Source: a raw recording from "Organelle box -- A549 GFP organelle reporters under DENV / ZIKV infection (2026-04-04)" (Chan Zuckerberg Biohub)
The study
Live A549 human lung adenocarcinoma cells, each well carrying one GFP-tagged organelle marker, were imaged in 3D every 6 h on a spinning-disk confocal, either uninfected or infected with Dengue or Zika virus. The collection allows organelles and cell shape to be compared across these conditions. The GOLGA2 line has two wells per condition.

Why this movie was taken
It is one of 18 uninfected control fields with this marker (wells B1 and B4); this field is from B1, and no virus was added. Left panel: GFP-tagged GOLGA2, a Golgi apparatus marker, as a maximum projection that may not span the whole cell depth, shown reduced in size with gamma 0.7 and fixed contrast; the brightest parts can saturate. Right panel: label-free phase of the same field, one plane, reconstructed from brightfield. There is no nuclear, membrane or infection channel. Five frames, at 0, 6, 12, 18 and 24 h after the first frame; 0.352 µm per pixel. Cells can move, divide or detach unseen between frames. Bleaching, drift and focus are uncorrected. Fields of one well may overlap and are not independent replicates. The field was not chosen for any event.

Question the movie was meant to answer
Without virus, what do the GOLGA2 signal and the cells' shape, number and position look like over 24 h, and do they change, as a baseline for the infected wells?

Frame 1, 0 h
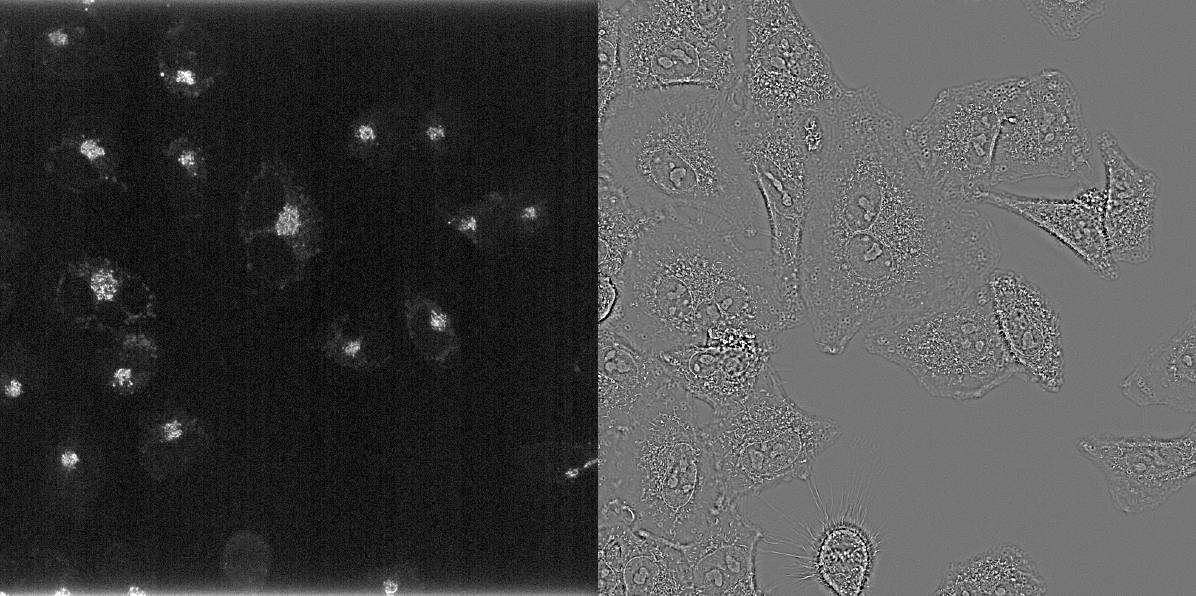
GOLGA2 (GM130) is a golgin on the cis face of the Golgi, where it helps tether vesicles arriving from the ER and supports the linking of stacks into a ribbon. In interphase cells, dynein normally gathers that ribbon near the centrosome, beside the nucleus. Dengue and Zika replicate on ER membranes and send new virions out through the Golgi, so these uninfected A549 cells show how much Golgi shape and cell behaviour vary without virus.

Most cells are in interphase: spread, with clear nuclei and nucleoli, each holding one compact juxtanuclear Golgi. The close-up resolves it into bright granules and short strands, probably linked stacks, with faint puncta around the nuclei that could be peripheral Golgi elements or ER-exit-site carriers. Two giant cells are multinucleate, one with two nuclei and one with two large nuclei and a smaller third. In each, a single, larger Golgi sits where the nuclei meet, as if they share one organizing centre.

One cell at the lower edge has rounded up on radiating retraction fibres, and its GOLGA2 is a dim, even haze with no ribbon. That fits mitosis, when CDK1 phosphorylation of GM130 helps disassemble the Golgi, though chromosomes are unlabelled and a weakly tagged cell would look similar. The cells form a crowded patch over about two-thirds of the field, with open substrate beyond it for spreading and division.

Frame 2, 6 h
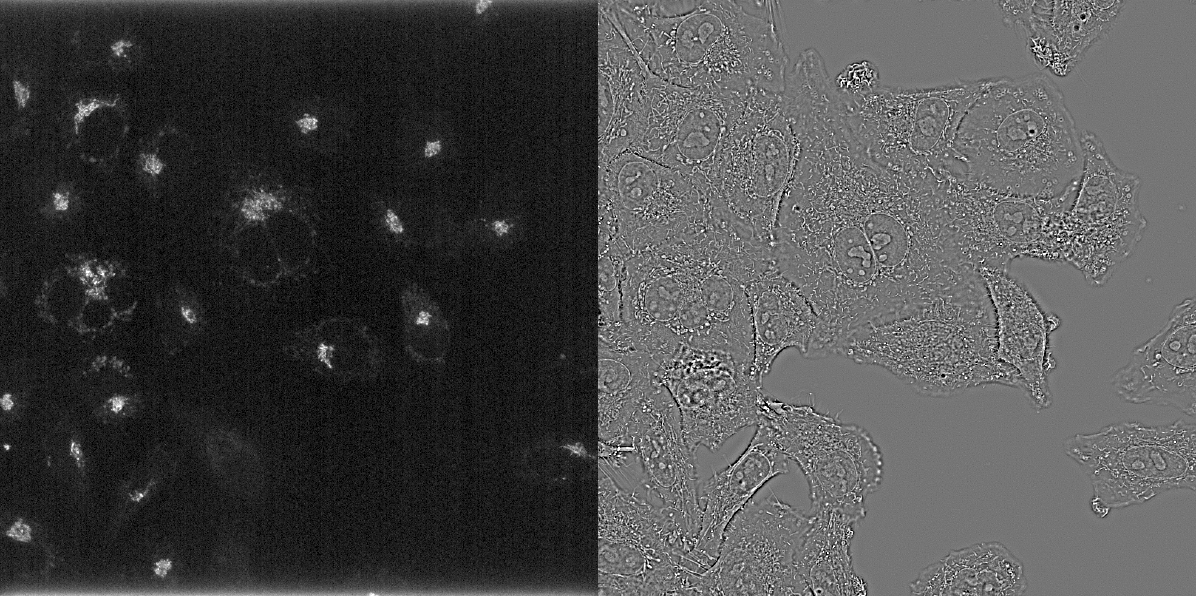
The Golgi stays beside the nucleus in most cells, but its packing loosens in the two giant cells. In the larger one, the nuclei now lie pressed side by side and the Golgi sits off one end of the pair rather than at their junction, its compact cluster opened into a broader patch of granules. In its trinucleate neighbour, the main cluster stays in the cleft where the nuclei meet but opens outward beyond it, while faint elements line the nuclei. Another Golgi stretches along its nucleus as a crescent. Microtubule-based repositioning of nuclei and centrosome probably underlies these shifts, so moderate spreading needs no virus.

The rounded cell is gone. Spread cells occupy its area, one with a ruffled edge, and two of them show only diffuse GOLGA2 haze, each slightly dimmer than the rounded cell's. One cell replaced by two with the same unusual signal suggests that it divided and these are its daughters, though the division was not captured. A ribbon normally re-forms within a few hours, so its absence in both suggests weak or mislocalised tag. The rounded cell was then probably both mitotic and poorly tagged, and its haze cannot by itself show Golgi disassembly.

Elsewhere, cells spread and closed a gap between neighbours, while much substrate remains open.

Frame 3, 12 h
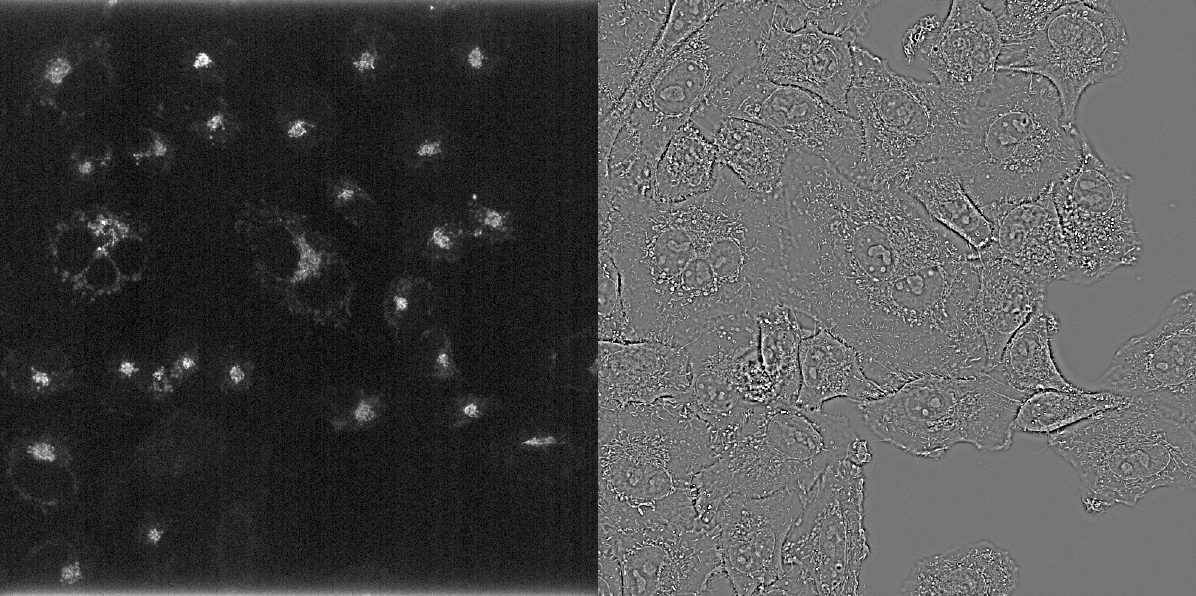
The two giant cells now diverge. In the larger one, the nuclei have moved apart and GOLGA2 again fills the cleft between them as a dense wedge, so its displacement at 6 h was reversible. Its trinucleate neighbour loosens further: the cluster has opened into a network of strands reaching into the junction of the nuclei, with many separate puncta lining them. Nuclear movement and dynein pulling toward clustered centrosomes could produce both layouts.

The field holds more cells and more separate Golgi, and the sheet now covers about four-fifths of it. Two small adjoining cells, each with a small Golgi trailing fragments toward the other, could be recent daughters still rebuilding ribbons, though no mitosis was caught and cells may have migrated in. Spreading cells have closed the lower gaps, and the sheet has joined a previously separate cell.

Near the former rounded cell, diffuse GOLGA2 haze persists in two spread cells, now at least six hours after any division. That is long for a ribbon still rebuilding after mitosis, and favours weak or mislocalised tag in these cells.

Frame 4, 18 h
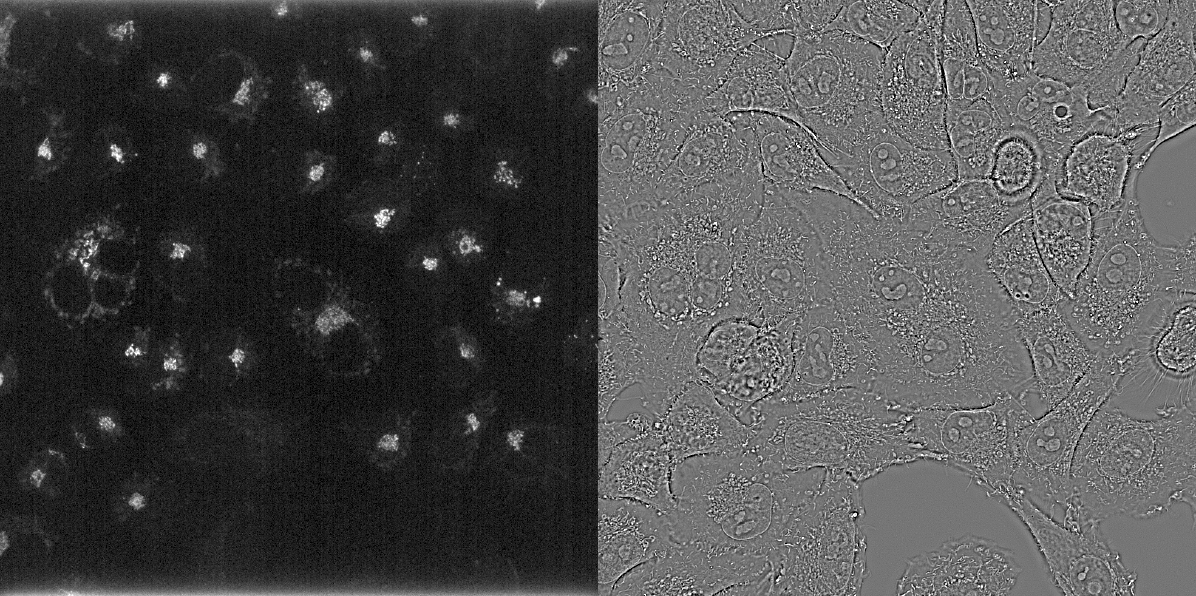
Several cells round up together while the sheet fills in. One at the outer edge hangs on radiating retraction fibres with only sparse, faint GOLGA2 puncta, and its visible outline is indented, as in a cell beginning to cleave. A small, round inner cell has similarly dim, scattered puncta, while two plumper neighbours contain loose granules or a Golgi opened into a ring. Together these fit different degrees of mitotic or premitotic Golgi breakup, but without DNA, mitosis is unproven and rounding before detachment remains possible. Their discrete puncta contrast with the even haze of the 0 h cell, which was probably weakly tagged; GOLGA2 haze persists in spread cells near its former place.

Separate Golgi rise from the high 20s to the high 30s, and the sheet covers all but about 6% of the field, so division, migration or both add cells without virus. The small pair seen at 12 h is probably the two spread cells that now hold compact Golgi there. Elsewhere, a dense, vesicle-rich body has swollen into a large rounded profile about 30 µm across, with two compact Golgi and dim granules in its area.

The giant cells stay intact. The trinucleate cell's nuclei rearrange and its Golgi breaks into more separate clumps, still strongest toward their junction; the larger cell's Golgi rounds up between its two nuclei. Shared microtubule organization probably keeps re-centring the larger cell's Golgi as its nuclei move, and holds the trinucleate cell's less tightly.

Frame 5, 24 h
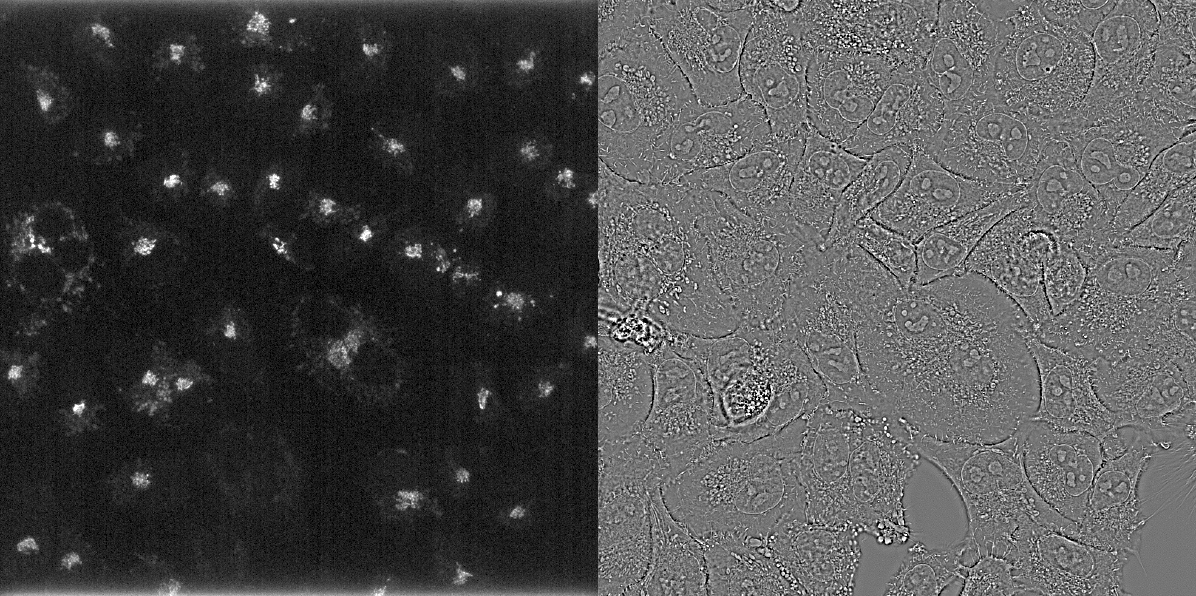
The sheet nears confluence as the cells rounded at 18 h can no longer be recognised and spread cells fill most of their area. Separate Golgi rise from the high 30s to the mid-40s. Two small adjoining cells with loose, scattered GOLGA2 granules lie among the place of that rounded group, nearest the plump cell whose Golgi had opened into a ring. This favours mitosis followed by Golgi rebuilding over death for at least some, but unseen division, migration and detachment leave lineages unproven. Retraction fibres now cross the last open substrate from the side of the field, so another cell has probably just rounded or withdrawn beyond view.

The larger giant cell keeps its Golgi in the cleft between its nuclei. The trinucleate cell's Golgi stays as loose as at 18 h: bright strands still reach the nuclear junction while fainter elements line the nuclei and scatter beyond them, so central gathering is incomplete there.

A dense granular body lies within or against a spread cell, between two nuclei and two compact Golgi, with dim GOLGA2-channel granules over it; a refractile clump abuts the trinucleate cell. Both could be dying or engulfed material. Spread cells near the lower edge retain only GOLGA2 haze, one of them apparently with two nuclei, supporting weak tagging. Baseline Golgi are thus mostly compact and juxtanuclear, with loosened exceptions, in a growing sheet.

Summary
A549 cells maintain a Golgi ribbon through tethering and stack linking, in which GOLGA2 takes part, and through dynein pulling toward the centrosome. At every time point most interphase cells hold one compact juxtanuclear Golgi. The population grows from a patch with about 20 separate Golgi at 0 h to the high 20s at 12 h, high 30s at 18 h and mid-40s at 24 h, while cell cover rises from about two-thirds of the field to nearly all of it. This approximate doubling fits about one division cycle (untreated A549 doubled in about 24 h in another study [PMC7781920]), but cells could also migrate in across the open edges.

Two multinucleate giants show that Golgi packing is dynamic. The larger cell's Golgi sits between its nuclei at 0 h, shifts to one end of the pair at 6 h, then returns to the cleft from 12 h onward. The trinucleate cell's Golgi opens from a compact cluster at 0 h into a loose network by 12 h and stays loose to 24 h. Cells rounded at 18 h contain sparse or granular GOLGA2, and spread cells occupy most of their area by 24 h, probably after mitosis. The cell rounded at 0 h gives way to two spread cells with the same GOLGA2 haze, so it probably divided and was also weakly tagged.

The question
Without virus, GOLGA2 stays mostly compact and juxtanuclear in all five frames. Loosened Golgi occur mainly in the giant cells (the trinucleate one from 6 h to 24 h), and scattered granules in rounded or small paired cells (12, 18 and 24 h). Cells go from a patch with open substrate to a near-confluent, more closely packed sheet, and number roughly doubles by Golgi count. Cells also change place: the Golgi of the larger giant ends about 50 µm from its start, and the trinucleate cell's about 28 µm in a different direction, so this is not simply stage drift.

The movie answers the question partly. Golgi arrangement and crowding are clear. Division, death and most individual paths are not, because 6 h gaps break lineages and DNA is unlabelled. Golgi counts miss weakly tagged cells and Golgi cut off at the field edge. Intensity trends are unsafe given saturation, bleaching and focus. One field cannot represent the well, and virus effects need the infected fields.

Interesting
1. Both giant cells keep Golgi at the junction of their nuclei for most of the day, and each Golgi covers about three times the area of a typical neighbour's, but only the larger cell keeps it in one cohesive cluster. Extra centrosomes may cluster into one organizing centre, perhaps after failed cytokinesis or fusion, and may do so less well with three nuclei. The difference is well supported, the mechanism a guess. Centrin and tubulin labelling with dynein inhibition would test it.

2. A dense, vesicle-rich body or cell occupies about the same place from 0 to 24 h, with dim granules in the GOLGA2 channel over or beside it each time. It looks large and round at 18 h and smaller within a spread cell's outline at 24 h, between two nuclei and two compact Golgi. It could be a stressed cell, or one being engulfed and degraded, and its granules could be autofluorescent. That it is one object is fairly likely; what it is remains uncertain. Membrane and lysosome dyes, a death marker and imaging every few minutes would help.

3. Two spread cells near the lower edge show GOLGA2 haze without a ribbon at 6 h, and hazy cells remain there to 24 h. Similar ribbonless cells appear in another uninfected field of this well and in one of the other uninfected well. Weak or mislocalised tag is likelier than true Golgi loss, with moderate confidence, and such cells must not be read as virus effects. Staining endogenous GM130 and another Golgi protein would decide.

